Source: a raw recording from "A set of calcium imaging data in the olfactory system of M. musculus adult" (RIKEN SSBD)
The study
In vivo two-photon GCaMP imaging of sensory neuron cell bodies, their axon terminals in glomeruli, and mitral/tufted cells. The collection compares activity during nasal airflow (natural breathing, artificial sniffing or continuous flow) and during odors at several dilutions.

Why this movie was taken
It is one recording of many, not chosen for its content. A living, tracheotomized mouse; GCaMP3 in mitral/tufted cells (dendrites in glomeruli, inferred). Odor: valeraldehyde 1:100 (inferred from label) for 12 s, under artificial sniffing, one cycle per 0.6 s (inferred). Stimulus times were not recorded; onset near 55 s is inferred from other sampled trials in the series, which would put the end near 67 s. Both panels show the same 457 x 16 µm strip, 0.66 µm per pixel. Top: fluorescence. Bottom: dF/F against the mean of 48-53 s; black no change, red to yellow to white increase, blue to cyan decrease. 249 frames, 0.112 s apart, each the mean of 4 scans, covering 48.0-75.8 s of 81 s. Blurred; no motion or bleaching correction, so movement or focus shifts can mimic signal. No structure is labelled.

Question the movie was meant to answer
Does fluorescence in this strip change around the odor exposure or with the sniff cycle, and if so where, when and in which direction?

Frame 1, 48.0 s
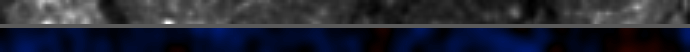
Mitral and tufted cells, the output neurons of the olfactory bulb, each send an apical dendrite into a glomerulus, where axons of sensory neurons sharing one odorant receptor excite them. Periglomerular and short-axon cells shape that input, so an odor can excite one glomerulus's output cells while suppressing another's. GCaMP3 brightens as calcium enters through channels opened by spikes and synaptic depolarization, and lags firing by tenths of a second; a fall in its signal can report a loss of ongoing activity. Because the mouse breathes through a tracheal tube, the artificial sniff sets nasal airflow. Sensory neurons in other studies respond to airflow pressure as well as odor, so sniffing alone may drive these dendrites before valeraldehyde arrives, probably near 55 s.

The dendrites are now in their pre-odor state. GCaMP3 fluorescence is uneven, with brighter textured neuropil toward both ends of the strip, probably glomerular tufts, and dark gaps that could be vessels or tissue between glomeruli. Most of the strip sits slightly below its baseline mean, with weak increases in a few patches, notably within the bright neuropil at one end. This frame belongs to the baseline itself, so such small deviations could be noise, slight movement or sniff phase; one frame cannot separate them.

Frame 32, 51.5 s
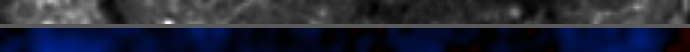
The mitral and tufted dendrites already follow the sniff before any odor, with no sustained activation. In the bright neuropil at one end, next to the dark gap, GCaMP3 fluorescence swings about 8% either side of its mean once every 0.6 s, the period of the artificial sniff, through nearly six cycles; the bright neuropil at the opposite end swings about 7%. The middle and the dim neuropil beyond it oscillate more weakly, by 3-4%, and crest up to 0.1 s later. The weak increase seen in the first frame and the dips since then are therefore parts of one rhythm, not separate events.

Airflow alone probably drives this input, since moving air entrains sensory neurons without odor, partly through mechanosensation [PMC7378796]. Different strengths and crest times suggest glomeruli whose sensory inputs follow the airflow differently. Sideways movement is far below a micrometre, and the unequal timing fits poorly with one shared displacement, although sniff-locked focus change cannot be fully excluded.

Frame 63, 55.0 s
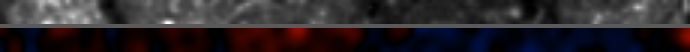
The mitral and tufted dendrites keep following the sniff and show no net rise before odor. In the bright neuropil beside the dark gap, GCaMP3 fluorescence continues to swing between about 7% above and 9-12% below its mean every 0.6 s, and the latest crest, at 54.8 s, is no larger than those before it. The far-end neuropil oscillates as strongly, running a few percent low between about 52 and 53.5 s before returning to its usual range.

The middle neuropil crests slightly later than the neuropil beside the gap, so it is still raised at 54.9 s while that neighbour is already falling. Such offsets make the strip look patchy at any one moment without any group having started a response. Airflow-driven sensory input remains the likely source; the dendrites' excitability looks unchanged, and nothing yet points to valeraldehyde.

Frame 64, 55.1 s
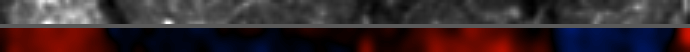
The mitral/tufted dendrites at the end bounded by the dark gap, and those in the stretch that was dimmest before odor, now probably begin a response to valeraldehyde. GCaMP3 fluorescence in both rises to about 14% above baseline within 0.11 s, already beyond any crest of the preceding rhythm. The timing is also wrong for an ordinary sniff: the neuropil beside the gap should be near its trough now, 0.6 s after the last one. Its rise stops at the gap, as expected if one glomerulus's output cells share an input, and its bright landmarks stay in place, so a sideways shift is unlikely.

The middle falls back from its sniff crest to baseline, and the far end is in its sniff trough, so neither has responded yet. Odor onset was itself inferred from signals like this, so the interval from valve to response cannot be judged here, but a rise at nearly the same time in repeat trials fits a timed stimulus.

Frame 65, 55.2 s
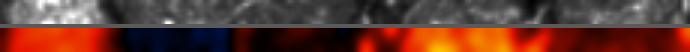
Mitral/tufted dendrites in two separate stretches of neuropil are now probably taking in calcium in response to valeraldehyde. GCaMP3 fluorescence climbs for a second consecutive frame, to about 35% above baseline in the neuropil bounded by the dark gap and nearly 50% in the stretch that had just crossed baseline. The far-end dendrites, just in their sniff trough, reverse to a weak rise of about 11%, while the tissue beyond the dark gap stays slightly below baseline and the middle near zero.

This spatial selectivity fits glomeruli receiving different sensory input, and argues against uniform brightening. Fine texture brightens largely in place, so sideways movement is a poor explanation.

A sniff of clean air is also a poor explanation: no earlier sniff lifted these two stretches by more than about 9%. Odor molecules reaching sensitive receptors on this inhalation would explain a jump of this size, with airflow still setting its timing.

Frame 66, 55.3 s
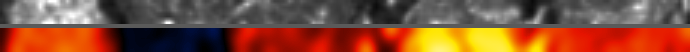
The mitral/tufted dendrites along most of the strip are now probably gaining calcium, with different neighbourhoods on different schedules. In the most active stretch GCaMP3 climbs for a third frame, to about 80% above baseline. The neuropil bounded by the dark gap gains only a little, reaching about 43%, so its rise is slowing. The far-end dendrites climb clearly, to about 32%, and the middle, near zero a frame ago, joins at about 21%.

The tissue beyond the dark gap stays slightly below baseline, and its border with the rising middle is sharp without an obvious gap in the fluorescence. This suggests adjoining glomeruli with different input, and argues against uniform brightening; inhibition there is possible, but the deficit is too small to show it.

Staggered recruitment, with the middle about 0.2 s behind the first groups, fits afferent input of differing strength or latency. The rise is now many times any odor-free sniff response, so valeraldehyde is its likely cause, delivered within a single sniff.

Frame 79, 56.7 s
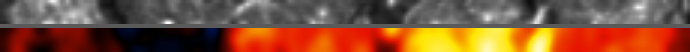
Mitral/tufted dendrites in the most active stretch now probably receive sustained odor excitation delivered in sniff-timed pulses. Their GCaMP3 signal stays high for 1.4 s, cresting at about 110% near 55.8 s and slightly lower near 56.5 s, with a fall of about 30% between. The narrow bright process beside them climbs to about 100%. The middle and far-end dendrites remain raised and pulse too, between about 25 and 45-50%.

The groups pulse at different times: the most active stretch crests about 0.1 s before the far end and nearly 0.15 s before the middle, and earlier in the sniff cycle than it did before odor. One shared movement would lift all groups together, so sniff-locked input of different latency fits better. Valeraldehyde thus changes the timing of these cells' activity as well as its amount.

The neuropil bounded by the dark gap crests lower with each sniff, at about 45 and then 34%. Its low value at 56.7 s is a sniff trough on this declining response, so adaptation or inhibition has probably begun.

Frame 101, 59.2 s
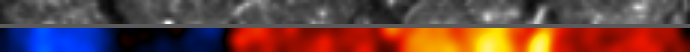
The mitral/tufted dendrites in the neuropil bounded by the dark gap now pass from excitation to probable suppression, one sniff at a time. Their GCaMP3 crests sink from about 23% at 57.0 s to 13% at 57.6 s and 3% at 58.2 s, the last to exceed baseline; by 59.2 s the trough reaches about -22%. The whole bright neuropil dims with its landmarks in place and the loss largely stops at the gap, so bleaching or sideways movement fits poorly.

Inhibition recruited by active glomeruli, through short-axon, periglomerular or granule cells, could silence ongoing firing here. Loss of sensory drive is at least as plausible: in other mice, suppressed calcium in these cells nearly always came with suppressed glutamate input [PMC8059884].

The strongest stretch stays excited but its crests decline steadily, from about 106 to 91%, so its low value at 59.2 s is only a sniff trough. The middle and far end also pulse with each sniff, and their crests drift down to about 31 and 37%.

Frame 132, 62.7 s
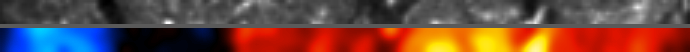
The mitral/tufted dendrites in the neuropil bounded by the dark gap are now probably held under deepening suppression, which also erases their sniff rhythm. Their GCaMP3 deficit grows from about 22 to 35% over 3.5 s, about six sniffs, while the sniff swing shrinks to a few percent. This is slower than GCaMP3's own decay, so it suggests progressively lower firing, perhaps from sustained inhibition or withdrawn sensory drive; GCaMP3 may also report small transients poorly at such low calcium. Neighbours still pulse at the same moments and the tissue beyond the gap stays near baseline, so strip-wide bleaching or focus drift fits poorly.

The strongest stretch stays excited, but its crests decline from about 89% at 59.4 s to 74% at 62.6 s, as the sniff swing itself persists. Its low moments around 61.0 and 61.6 s are sniff troughs. Slow adaptation of receptors or terminals could lower each sniff's response. The middle and far-end dendrites also weaken slightly from sniff to sniff.

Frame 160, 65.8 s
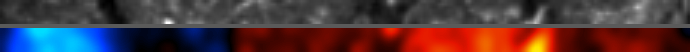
Excitation in the mitral/tufted dendrites continues to wane slowly and in parallel, with each sniff still producing a clear pulse. In the strongest stretch, GCaMP3 crests fall from about 73% at 63.1 s to 60% at 65.5 s, while the swing from crest to trough stays near 25-30%. Crests in the far end and middle slip from about 33 and 30% to 29 and 21%. The narrow process beside the strongest stretch holds the largest increase. The low values at 65.8 s are a sniff trough, so no group has stopped responding.

Suppression does not lift: the neuropil bounded by the dark gap sinks to about -39% and no longer pulses detectably, and the tissue beyond stays slightly below baseline.

A slow decline with preserved pulses fits adaptation of sensory neurons or presynaptic inhibition of their terminals better than odor ending early. The shared trend could include some bleaching or focus drift, but these would not deepen the neighbour's suppression and silence its rhythm.

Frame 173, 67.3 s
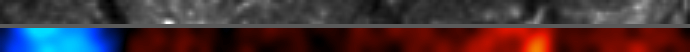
The mitral/tufted dendrites in the strongest stretch now probably stop receiving odor pulses, close to valeraldehyde's inferred end. Their GCaMP3 signal makes two ordinary sniff crests of about 60%, at 66.1 and 66.7 s, then falls without the next rise, due near 67.3 s. By then the half nearest the middle is about 12% above baseline, the half beside the narrow process about 20%, and the process itself still 37%. The fall begins as the usual descent between sniffs and simply continues, so residual calcium clearing is enough to explain its speed.

The middle dendrites also give their last crests at 66.3 and 66.8 s and sink to about 5%. Loss of the pulse in all excited groups within one sniff fits odor leaving the inhaled air.

Meanwhile the tissue beyond the dark gap, slightly below baseline through most of the odor, rises to about 7%. Release from inhibition or a sniff response of its own is possible. Suppression across the gap persists, so any recovery there is slower.

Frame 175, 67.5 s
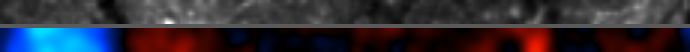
The mitral/tufted dendrites in the strongest stretch now probably lose nearly all their remaining excitation. GCaMP3 beside the narrow process falls from about 20 to 6% in 0.22 s, passing through the moment when the next sniff crest was due without any rise. The process weakens from 37 to 22% but stays raised, perhaps because its calcium load was larger or clears more slowly. The middle and far-end dendrites also reach baseline, some patches dipping just below it.

The missing crest separates this from a sniff trough: input has failed, and the smooth fall fits residual calcium clearing over a few tenths of a second. A focus shift is a weaker explanation, since the neighbourhoods lose signal in proportion to their earlier excitation.

The tissue beyond the dark gap instead crests near 67.4 s, at about 11%, roughly twice its pre-odor sniff crests, so uniform dimming fits poorly. Release from inhibition remains a guess. Across the gap the suppressed dendrites barely change, so their firing shows no sign of resuming yet.

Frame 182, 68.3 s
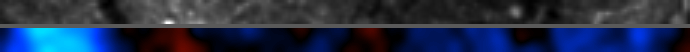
The mitral/tufted dendrites in the strongest stretch have now probably lost their odor-driven excitation. Over 0.8 s, more than one sniff cycle, their GCaMP3 signal declines smoothly with no rebound, which supports failing valeraldehyde input. The narrow process outlasts the surrounding dendrites, staying raised to 67.7 s, but is near baseline by 68.0 s.

The strongest stretch then passes below baseline, to about -10% at 68.3 s, and the far end reaches about -14%. Residual calcium clearing would only return them to baseline, so this undershoot suggests lower firing than before odor, perhaps from adapted sensory input, lingering inhibition or afterhyperpolarization. The same undershoot follows odor in repeat trials that each start again at about the usual brightness, so bleaching or chance focus drift fits poorly.

The tissue beyond the dark gap pulses with the sniff, cresting at about 15% near 67.9 s, some two to three times its pre-odor crests. Its rise is therefore a stronger response to each sniff, as release from inhibition or an odor-offset response would give. Across the gap the suppressed dendrites remain almost unchanged.

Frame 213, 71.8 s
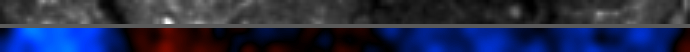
The mitral/tufted dendrites in the neuropil bounded by the dark gap now probably begin to recover from suppression, and their sniff rhythm returns with the signal. Their GCaMP3 deficit stays near 39% to 69.4 s, then shrinks in sniff-timed steps, with crests of about -32% at 70.2 s, -25% at 70.8 s and -20% at 71.5 s. A recovery spread over several sniffs is slower than the indicator's own kinetics, so firing probably resumes gradually as sensory input returns or inhibition fades. Bright spots re-emerge from about 69.5 s where the neuropil had its landmarks before odor, so the same processes are regaining calcium.

The formerly most active stretch behaves differently: it stays 10-15% below baseline and flat, with almost none of its pre-odor sniff swing. Focus drift or bleaching would lower its brightness without abolishing the rhythm, so these cells, or their sensory input, have probably stopped following airflow. The far end also sits low but still pulses by about 5%. The tissue beyond the gap pulses between baseline and about 14%, and the middle shows no new response.

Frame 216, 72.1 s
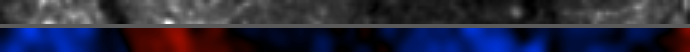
The mitral/tufted dendrites in the neuropil bounded by the dark gap gain calcium on the upstroke of one sniff, on top of their slow recovery. Their GCaMP3 deficit shrinks from about 27 to 14% between 71.7 and 72.1 s, with the largest step at 72.0 s. The upstroke follows the previous one by one 0.6 s cycle, so sniff-driven sensory input reaching cells with weakening suppression fits. The return of firing is therefore paced by the sniff rather than smooth. The bright texture moves by only about 0.1 µm, too little to explain the change.

Beyond the gap, the dendrites dip almost to baseline and then rise to about 11% by 72.1 s, about 0.1 s after the first group. The same lag separates their crests in earlier cycles, so the two groups probably follow the airflow at different phases.

The formerly most active stretch stays 10-16% below baseline without a pulse, so this sniff does not reach its calcium detectably.

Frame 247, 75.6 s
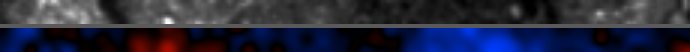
The mitral/tufted dendrites in the neuropil bounded by the dark gap have now probably regained most of their pre-odor drive, though not a steady pre-odor level. With each sniff their GCaMP3 crests climb, from about -9% at 72.6 s to zero at 74.4 s and slightly above at 75.1 s, while the troughs rise more slowly, from about -24 to -12%. The swing is close to its pre-odor size. Suppression thus outlasts valeraldehyde's inferred end by about 7 s, far longer than GCaMP3's kinetics, and its reversal argues against bleaching. Returning sniff-driven input or fading inhibition would fit.

The formerly most active dendrites keep a flat undershoot of 12-18%, still without a sniff pulse. One shared inhibition lifting everywhere is therefore unlikely; slower adaptation of their sensory input or of the cells themselves is more plausible. Dim resting fluorescence makes the exact size of this deficit uncertain.

Beyond the gap, the dendrites keep pulsing up to about 10-14% each sniff, strongest around a bright spot, so their raised response persists. The middle shows no new response.

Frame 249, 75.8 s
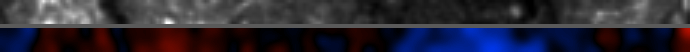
The mitral/tufted dendrites in the neuropil bounded by the dark gap now ride another sniff crest just above their pre-odor level, supporting nearly complete recovery of their airflow response. Their GCaMP3 signal rises from about -4 to 4% by 75.7 s and is back at zero at 75.8 s, while the outer edge stays below baseline. The preceding trough was near -12%, so averaged over the cycle these cells still sit a few percent low. Across the gap, the dendrites are a few percent above baseline on the same sniff, and parts of the middle rise slightly.

This small, on-time crest is what these dendrites did with each sniff before valeraldehyde; the odor response differed by being several times larger.

The formerly most active dendrites keep their undershoot without a clear pulse, so the sniff does not detectably raise their calcium. Lasting adaptation or inhibition therefore remains more likely than bleaching or focus drift, but which of the two is unresolved.

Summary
Mitral/tufted dendrites receive odor- and airflow-driven input from sensory axons in glomeruli, shaped by local inhibition; GCaMP3 reports the resulting calcium, lagging firing. Before odor the dendrites already pulsed every 0.6 s with the sniff, by about 8% in the brightest neuropil. From 55.1 s calcium rose in separate neighbourhoods, most strongly in one stretch, whose sniff crests reached about 110% near 55.8 s and declined steadily to 60% at 66.7 s; the middle and far end pulsed more weakly. Dendrites bounded by the dark gap rose about 45%, sank with each sniff, last exceeded baseline at 58.3 s and reached -39% while losing their rhythm. Tissue across the gap changed little during odor but pulsed more strongly after it. Excitation failed when the sniff crest due near 67.3 s did not come. The suppressed dendrites recovered in sniff-timed steps from about 70 s, whereas the most active stretch stayed below baseline and almost without pulses to 75.8 s. The synaptic cause of suppression is not shown; inhibition and withdrawn sensory drive are both possible.

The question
Yes. Fluorescence changes around the inferred odor period in opposite directions: an increase in the strongest stretch, middle and far end, and an increase followed by a decrease beside the dark gap. It also follows the sniff: a 0.6 s rhythm is present before odor, grows three- to fourfold in the strongest stretch during it, and disappears where calcium is suppressed. In the strongest stretch, crests also shift about 0.1 s earlier in the cycle during odor. Neighbours pulse at different phases with negligible sideways movement, so shared motion is unlikely, though no sniff record exists. Three repeats of the same odor show the same onset, suppression, undershoot and phase shift, so these are not chance drift or bleaching. Onset time remains inferred, and there is no airflow-only trial.

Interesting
1. Dendrites beside the gap switch from excitation to suppression that outlasts the inferred odor by about 7 s and erases their sniff rhythm. The sequence is certain, its cause is not: lateral inhibition could do it, but elsewhere suppressed calcium in these cells nearly always came with less glutamate input [PMC8059884]. Image sensory terminals or glutamate here, and block GABA receptors locally.

2. The most excited stretch stays 10-18% below its pre-odor level for about 8 s and almost stops following the sniff, in every repeat. Adapted sensory input would explain both; afterhyperpolarization or inhibition is possible. Vary odor duration and concentration, and image sensory terminals.

3. Tissue across the gap hardly responds to odor, yet its sniff crests afterwards reach about 15%, two to three times their pre-odor size, and borders the responsive middle sharply. Release from inhibition or an odor-offset response could cause this. Map glomeruli with an odor panel and compare odor-free trials.

